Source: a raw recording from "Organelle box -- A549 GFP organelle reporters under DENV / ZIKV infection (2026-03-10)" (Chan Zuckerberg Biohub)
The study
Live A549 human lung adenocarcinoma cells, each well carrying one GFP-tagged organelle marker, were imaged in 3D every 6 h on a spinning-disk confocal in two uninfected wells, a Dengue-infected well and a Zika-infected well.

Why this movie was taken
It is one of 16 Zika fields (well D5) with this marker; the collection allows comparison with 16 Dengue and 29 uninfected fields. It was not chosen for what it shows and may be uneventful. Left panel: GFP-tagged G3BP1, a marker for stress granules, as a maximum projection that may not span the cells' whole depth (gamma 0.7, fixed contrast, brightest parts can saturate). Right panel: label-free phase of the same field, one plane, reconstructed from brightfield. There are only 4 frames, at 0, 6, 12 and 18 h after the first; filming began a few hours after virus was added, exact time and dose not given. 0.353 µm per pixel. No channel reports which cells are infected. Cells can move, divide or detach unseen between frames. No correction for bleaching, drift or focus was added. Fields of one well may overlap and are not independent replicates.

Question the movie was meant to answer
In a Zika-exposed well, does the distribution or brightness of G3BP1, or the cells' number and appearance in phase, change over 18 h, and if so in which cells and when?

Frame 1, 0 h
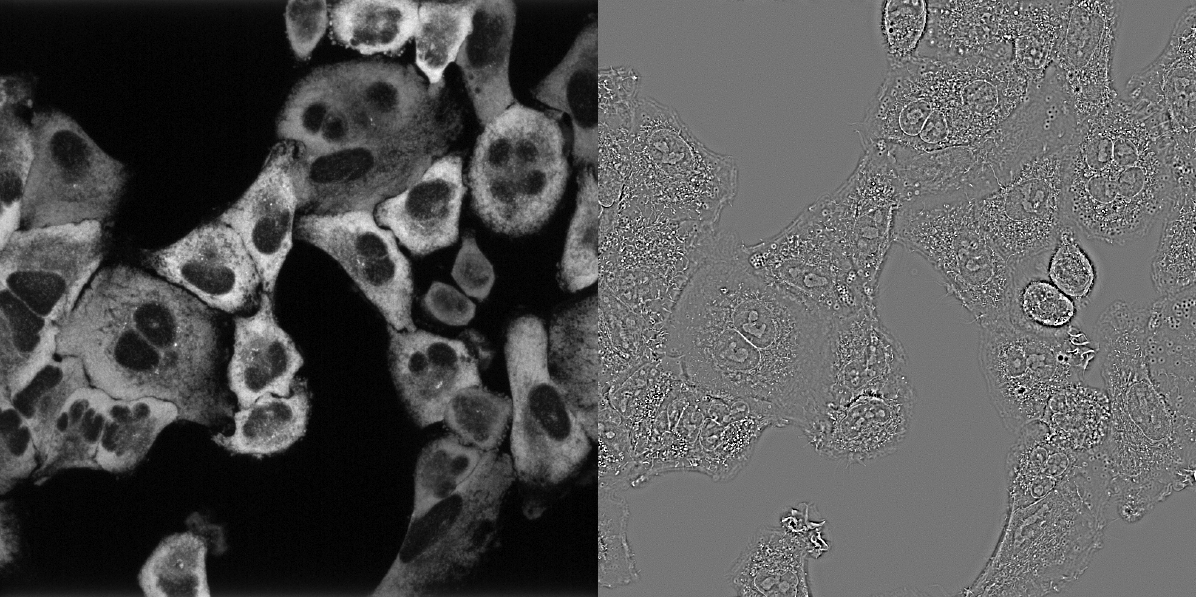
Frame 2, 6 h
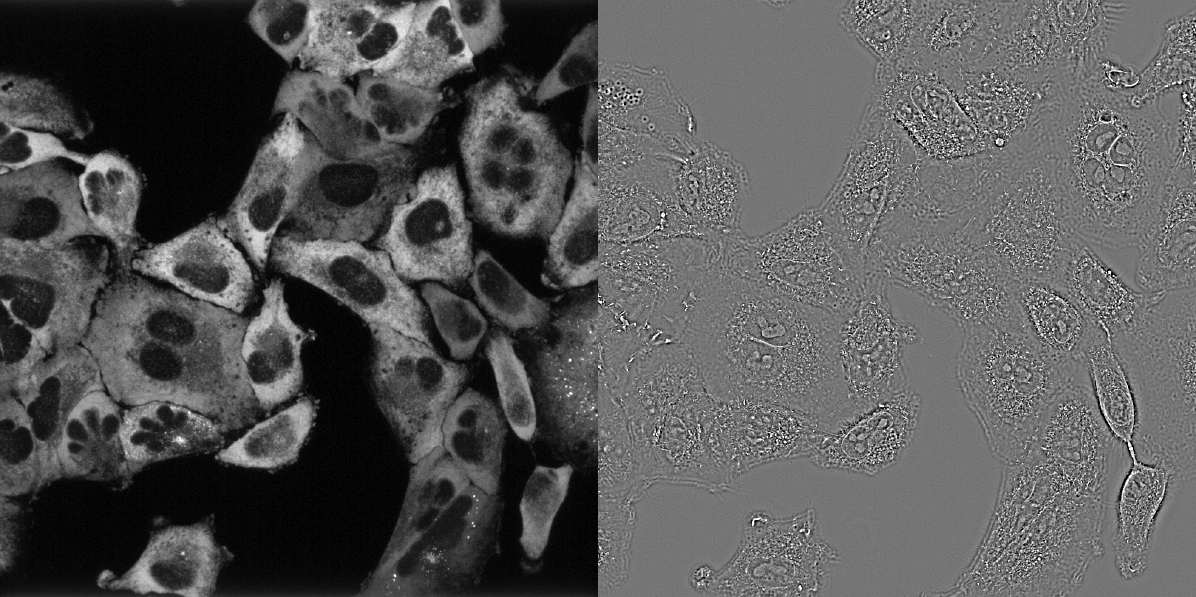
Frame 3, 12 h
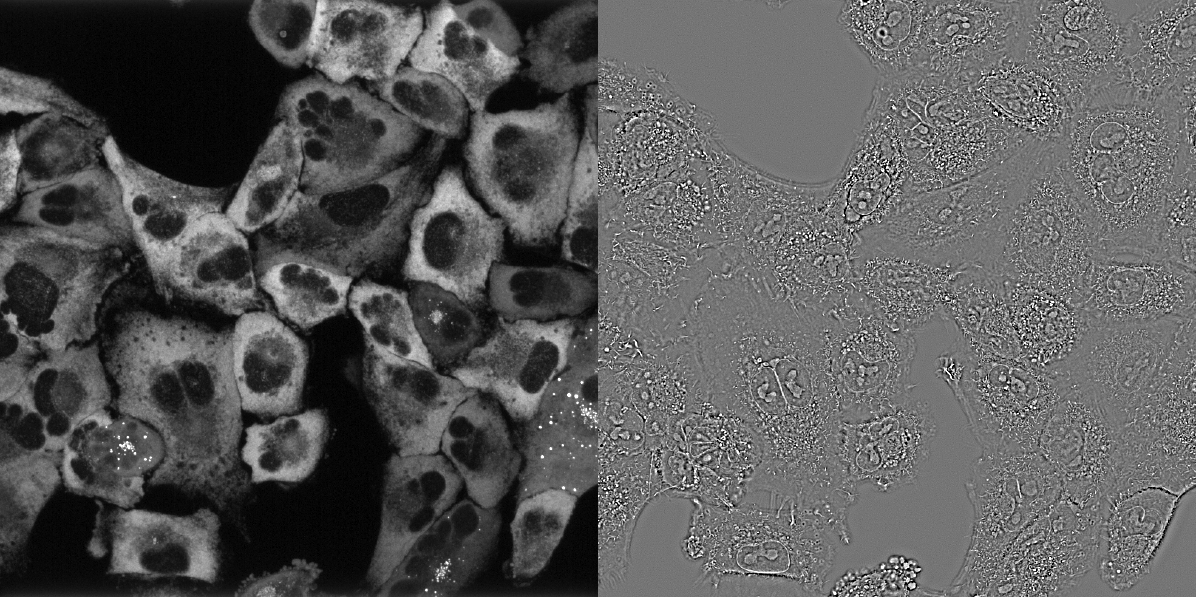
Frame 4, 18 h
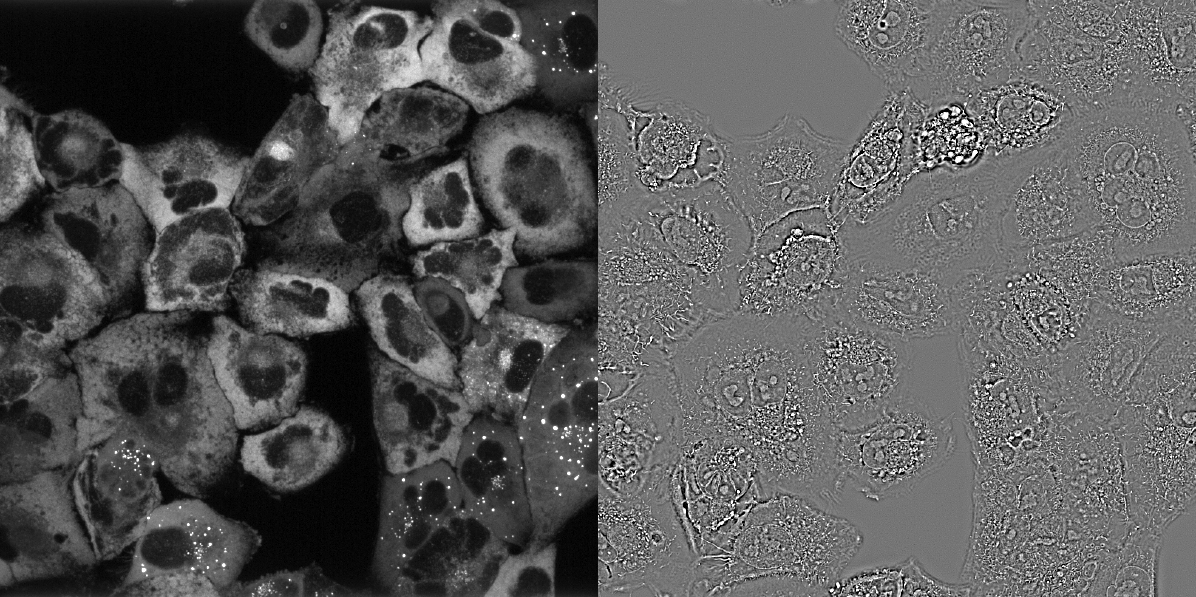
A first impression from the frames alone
Small puncta and perinuclear cores with vacuole-like spaces may be two alternative cell states. Seen at 18 h: the cells with the clearest rounded cores and G3BP1-free rings lack conspicuous puncta, while the strongly punctate dim cells do not show a comparable ringed core. Known: Zika can suppress stress granules in cells that replicate it, while double-stranded RNA sensing can produce G3BP1 condensates. Inference: the cores could mark cells in which virus controls G3BP1, and the puncta cells in which sensing through PKR or RNase L won, or they could be successive stages. The apparent separation rests on few cells, and mixed cells may exist in the lower right group.

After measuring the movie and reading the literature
Granule cells and vacuole-ringed cells only partly separate
In four fields of one Zika-exposed well, bright G3BP1 dots were seen in 5 of 16 cells with a vacuole-ringed core against 33 of 70 cells without a core, a difference chance can explain, so two alternative cell states are not shown.

The tests that matter most count against the two-state claim or cannot be made. Vacuole-ringed cells were not significantly short of puncta: 5/16 against 33/70 coreless cells (p=0.28). The main field alone gave no significant separation (p=0.42). No channel shows infection, dsRNA or phospho-eIF2α, so viral control and sensing are untested.

The two appearances are nevertheless real. Some cells carry compact bright G3BP1 puncta; others have a rounded core bordered by G3BP1-free spaces that phase shows as vacuoles. Both occur in all four Zika fields examined, from one well. One uninfected field had 0/26 punctate cells and no vacuole-ringed cell by viewing; one Dengue field had 6/36 punctate cells. Core scoring in controls was not systematic.

Pooling ringed and simple cores gives a negative association: 7/38 punctate against 33/70 (p=0.0035). I then found that three punctate cells with central clumps had been labelled coreless, which favours separation. Relabelled, it is 10/41 against 30/67 (p=0.041; p=0.073 at the lowest spot threshold). Omitting one field gives p=0.054. The signal comes largely from simple cores, yet indented nuclei exist at 0 h and in uninfected cells. One partly unblinded scorer and a detector chosen after a first attempt make this exploratory.

Time adds exceptions, not a rule. One ZIKV_5 cell was punctate at 12 h and vacuolated with few puncta at 18 h; one main-movie cell lost its cluster; two ringed cells showed none at 0, 6 or 12 h; one lower-left cell or overlapping pair shows puncta with vacuoles. Six-hour gaps hide brief events.

The maximum projection could overlap cells, hide pale cores beneath central puncta and omit rounded cell tops; spot removal could alter cores. These could contribute to the pooled association, though they do not easily create phase vacuoles or the puncta absent from the uninfected field. Punctate cells were not dimmer overall (p=0.86), but were dimmer than simple-core cells (p=0.032).

I infer overlapping, asynchronous responses. The components are known: G3BP1 at Zika replication sites (PMC6613768), perinuclear ER-rich compartments (PMC10754076), small RNase L-dependent bodies in A549 (PMC7008361) and variable RNase L responses to Dengue, with viral protein largely maintained (PMC8177694). In contrast, Vero cells infected without added stress showed no granules (PMC5531678). What remains new is only a weak live per-cell association needing blind scoring and staining.

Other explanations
1. Two alternative outcomes, about 0.15. For: pooled V+C separation, p=0.0035 or 0.041 after correcting label bias; some ringed cells (rows E, F) had no visible puncta at 0, 6 or 12 h. Against: ringed class p=0.28; mixed cells; one apparent switch; no infection marker.
2. Fixed sequence, puncta then vacuoles, about 0.10. For: one ZIKV_5 cell. Against: rows E and F. Puncta lasting under 6 h would be missed, and tracking was by eye.
3. Scoring, projection or visibility effect producing the pooled separation, about 0.20. Central puncta can hide a pale core; replacing spots with the local median can create or erase one; cells can overlap in the maximum projection; rounded cells may leave the projected depth. Relabelling three cells changed p from 0.0035 to 0.041, so this is a live rival.
4. Display or acquisition artefact creating the puncta or vacuoles themselves: very unlikely (under 0.05). Contrast is fixed, the uninfected field has 0/26 punctate cells, and vacuole borders show in the separate phase channel.

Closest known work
Nearest opened: PMC6613768 (passages). Zika disrupts arsenite-induced granules and G3BP1 localises with replication sites in fixed Huh7. Same: G3BP1 redistribution. Differs: infection markers present; no live puncta-versus-core scoring in passages read.
PMC5531678 (opened, a check, passages): Zika blocks arsenite granules in NS1-positive Vero cells (21.6% versus 81.4%); 0% granules in unstressed infected cells. Differs: puncta do appear here without added stress; the cells here are A549.
PMC7008361 (opened, a check, passages): dsRNA gives small spherical RNase L-dependent G3BP1 bodies in A549 and limits canonical granules. Same cell line and appearance; poly(I:C), no ringed core.
PMC8177694 (opened, a check, passages): RNase L response varies between Dengue-infected A549 cells; Dengue mRNA and protein production largely persist. Weighs against puncta meaning the virus lost.
PMC10754076 (opened, a check, passages): Zika gathers ER into perinuclear replication compartments; no G3BP1 in passages read.
Abstracts only: PMC5915449 (perinuclear Zika factory), PMC7697661 (vacuoles in infected neural progenitors), PMC11236161 and PMC5225315, PMC10653888: granules, eIF2α or translation.
Left as new: only the live, per-cell pairing of puncta with cores, which is weak here.

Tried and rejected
Field-wide spot counts included texture (77 spots uninfected at 18 h). The first per-cell detector counted septa; the strict one was chosen after seeing that result. Relabelling, thresholds, ambiguous-cell assignment and leave-one-field-out were then tested and weaken the finding. Not run: blind scoring by a second person, all 16 Zika fields, matched core scoring in controls, systematic tracking. Cannot be run: dsRNA, NS3, p-eIF2α or IFIT1 staining, and depth-resolved GFP. Withdrawn from my first version: that most tracked puncta persisted and that most ringed cells lacked earlier puncta, because those tallies were not recorded in a tool result.

